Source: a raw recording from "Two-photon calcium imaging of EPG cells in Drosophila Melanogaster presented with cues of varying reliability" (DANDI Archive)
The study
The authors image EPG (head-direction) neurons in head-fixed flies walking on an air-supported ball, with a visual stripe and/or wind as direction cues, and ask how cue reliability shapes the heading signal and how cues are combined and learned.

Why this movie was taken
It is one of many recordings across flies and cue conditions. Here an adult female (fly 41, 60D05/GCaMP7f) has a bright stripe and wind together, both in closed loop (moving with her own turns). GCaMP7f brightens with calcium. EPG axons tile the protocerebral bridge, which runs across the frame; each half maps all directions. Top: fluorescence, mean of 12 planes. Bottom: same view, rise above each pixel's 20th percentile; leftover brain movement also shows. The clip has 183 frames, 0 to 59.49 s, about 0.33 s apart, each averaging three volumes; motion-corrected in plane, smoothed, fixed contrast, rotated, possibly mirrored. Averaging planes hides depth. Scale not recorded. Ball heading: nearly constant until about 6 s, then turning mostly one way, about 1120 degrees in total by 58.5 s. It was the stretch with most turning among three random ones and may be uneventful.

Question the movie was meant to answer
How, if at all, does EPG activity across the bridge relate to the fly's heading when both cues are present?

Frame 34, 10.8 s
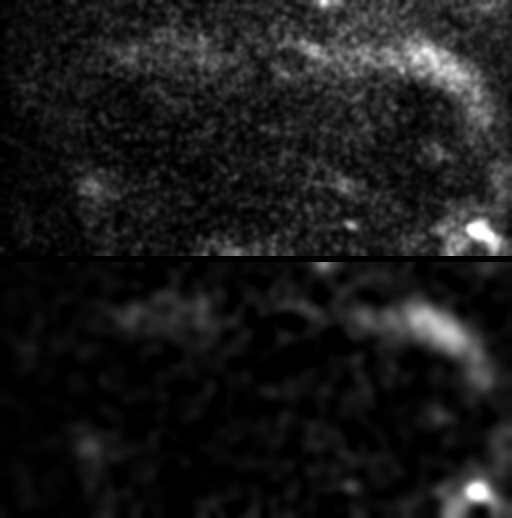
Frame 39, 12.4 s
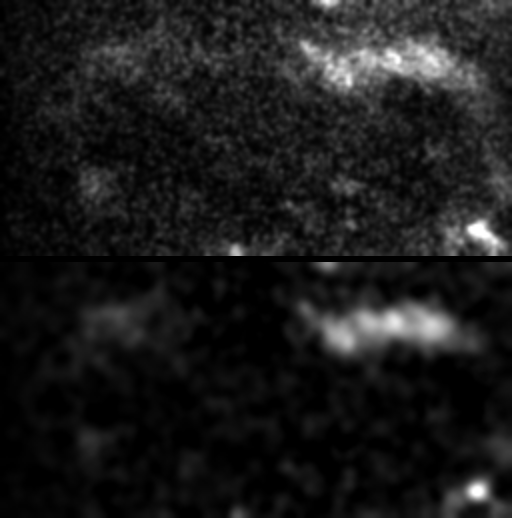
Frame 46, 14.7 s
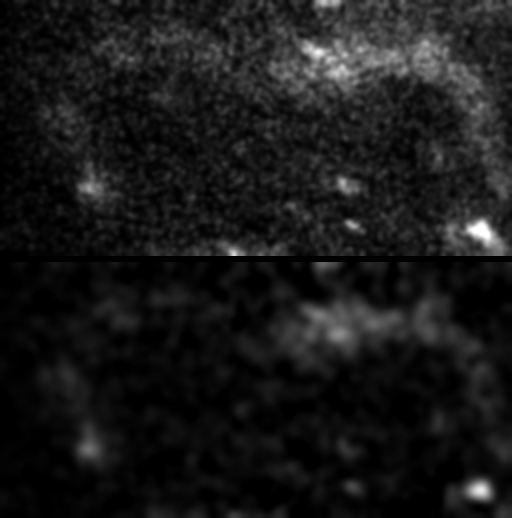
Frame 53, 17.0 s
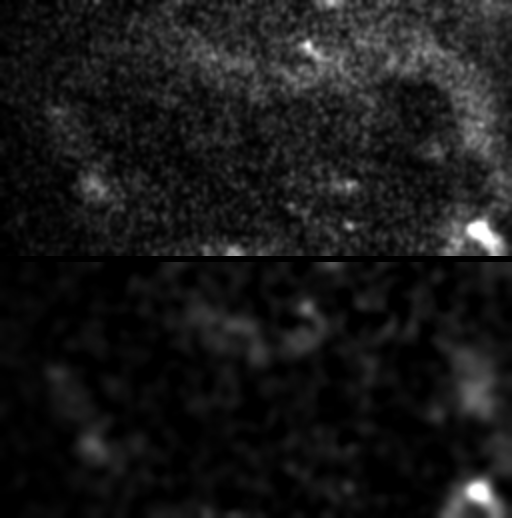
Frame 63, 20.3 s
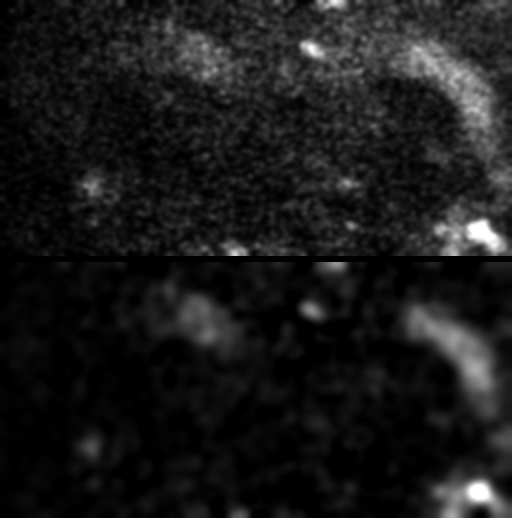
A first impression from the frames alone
The heading bump jumps by about one glomerulus at the same map position in every circuit. Seen: in all three circuits the EPG bump hovers in the outer arm, then its peak moves inward within one or two frames, and the other half's patch shifts in the matching direction. The notes find no matching surge in heading sampled every 1.5 s. Established: with eight glomeruli covering 360 degrees per half, one glomerulus is about 45 degrees, close to the estimated 40-50 degree step. The active lumps also sit at fixed places (12.4, 27.5, 44.1, 47.7 s), so the bump advances largely by trading strength between fixed glomeruli. Inference: a ring network built from few cells may have preferred resting positions. Coarse or uneven sampling by glomeruli is the main alternative. The two halves are offset by about half a glomerulus, so a pure sampling artefact should make them step at different times, whereas here they appear to step together.

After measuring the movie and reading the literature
Fly compass runs ahead at one heading
In one walking fly, the spot of brain activity that signals direction lagged the fly's turn and then ran ahead of it at about the same place in each of three turns around, but that place cannot be told apart from one direction relative to the stripe and wind.

EPG neurons carry one activity patch in each half of the bridge, and both should sweep across as the fly turns. They do: 1,118 degrees of bump travel for 1,120 of turning. Does the sweep hop at one place?

Three times it does. With brightness differences removed, the phase moves 43, 34 and 38 degrees in one frame at 10.8, 22.6 and 39.2 s, against about 5 degrees of noise, both halves in the same frames. Landmarks hardly move. Only one of the three happens without turning; two are two-frame surges. Each frame averages three volumes, so a fast ramp could look like a hop: abruptness finer than 0.33 s is untested. Averaging twelve planes hides depth but should not shift both halves together. The excerpt, chosen for most turning, covers only three laps.

The sturdier finding is slower. Bump minus heading rises 69, 44 and 58 degrees between headings 100 and 160, in 3 of 3 laps, and drifts back afterwards. The one-cycle pattern beats surrogates allowed any of eight harmonics (p 0.0007) and predicts held-out laps (r 0.62-0.86). In lap three the hop and the main climb are separate events.

The first reader proposed resting places of a ring made of few cells. That predicts about eight per lap. There is no eight-fold component in residual velocity in any of three clips, nor in dwell here, agreeing with Noorman et al. (PMC11537979), with limited power. The reader was right that sampling is a poor alternative: simulated smooth tracking wobbles by 5 degrees, not 30.

I favour a warp tied to heading or cue direction; uneven learned sensory input is an untested inference. The decisive test cannot be run: bump position and cue direction are locked together here. The fixed-place hop repeats in 0 of 2 testable movies. Same fly, wind only: no significant pattern (p 0.26), one fast ramp through the same stretch, and a larger catch-up elsewhere. Fly 32: weaker pattern (p 0.022, 3 of 4 held-out laps), steps at many positions. Coincidence with ordinary offset wander, already reported (PMC5440168), is a serious rival: the ten largest steps do not cluster (p 0.20), and frame velocity shows no once-per-lap term (p 0.23).

In the passages read, the source paper summarises offset by vector strength and distributions, not against heading. What is left as new is one fly's imperfect, lap-locked tracking.

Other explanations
1. Ordinary offset wander with fast noisy steps coinciding three times. For: top-ten steps do not cluster (p 0.20); steps everywhere in fly 32; wander is known; only three laps. Against: best-of-8 p 0.0007 and held-out laps r 0.62-0.86. About 0.22.

2. Fixed irregularity of the fly's own circuit at one map position. For: same stretch ran fast with wind only, one crossing. Against: larger catch-up elsewhere in that clip; inseparable from cue direction in the main one. About 0.18.

3. Discreteness from few cells (first reader). Predicts about eight resting places per lap. Residual velocity has no k = 8 component (p 0.24, 0.84, 0.86 in 0 of 3 clips) and none at 16; dwell not eight-fold, p 0.46. Limited power in 60 s. About 0.04.

4. Sampling, brightness or geometry. Simulated smooth tracking through uneven glomeruli: harmonic 5 deg (95th percentile 9.5), observed 30. Its largest steps reach 31 deg, but heading itself moves up to 25 deg per frame there; observed 34-43 during slower turning. Halves agree although the patches lie in differently shaped bridge parts. The simulation does not include depth or scattering. About 0.05.

5. Hidden brief turns: cannot leave a retained mismatch, but can sharpen a single step. About 0.01 alone.

6. Programmed cue jump: none in the 800 s two-cue block of the Fig. 5 protocol (7,344 volumes / 9.18 Hz = 800 s). The cue record itself was not available.

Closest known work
PMC11537979 (Noorman et al. 2024; opened, passages), the nearest: tests residual bump velocity against position with 8- and 16-fold sinusoids in the ellipsoid body in darkness and reports no apparent discreteness. Same: no eight-fold component here. Differs: darkness and EB there; cues and bridge here. Left as new: a once-per-lap deviation in one fly with cues present.

PMC5440168 (Turner-Evans et al. 2017; opened, passages): reports larger low-frequency shifts between population-vector phase and heading, citing Seelig and Jayaraman 2015. Same kind of wander; no lap-locked pattern in the passages read.

PMC5328262 (opened, passages): model in which landmark maps are plastic in offset and spacing, citing a 270-deg arena mapped onto 360 deg of compass. Differs: model; here the arena covers 360 deg.

PMC9286743 (not opened, abstract only): learned quasi-continuous ring attractor, a model.

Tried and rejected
Brightness-weighted phase (biased by bright glomeruli; gave 34, 18 and 34 deg steps). Brain motion, duplicated frames, focus. Dwell at 1, 2, 4, 8 per lap: none significant. Residual frame velocity at 1, 2, 4, 8, 16 per lap: none in three clips; interpolated 1.5 s heading makes this weak. A k = 4 offset term in the wind clip (p 0.0 by time shifts) had no match in residual velocity (p 0.83). Correction from the first version: the wind-only crossing is 70 vs 42 deg over 43.5-45.1 s (85 vs 46 to 45.4 s), not 88 vs 41; the per-lap offset swing is 66-83 deg in bins, not 80-90.

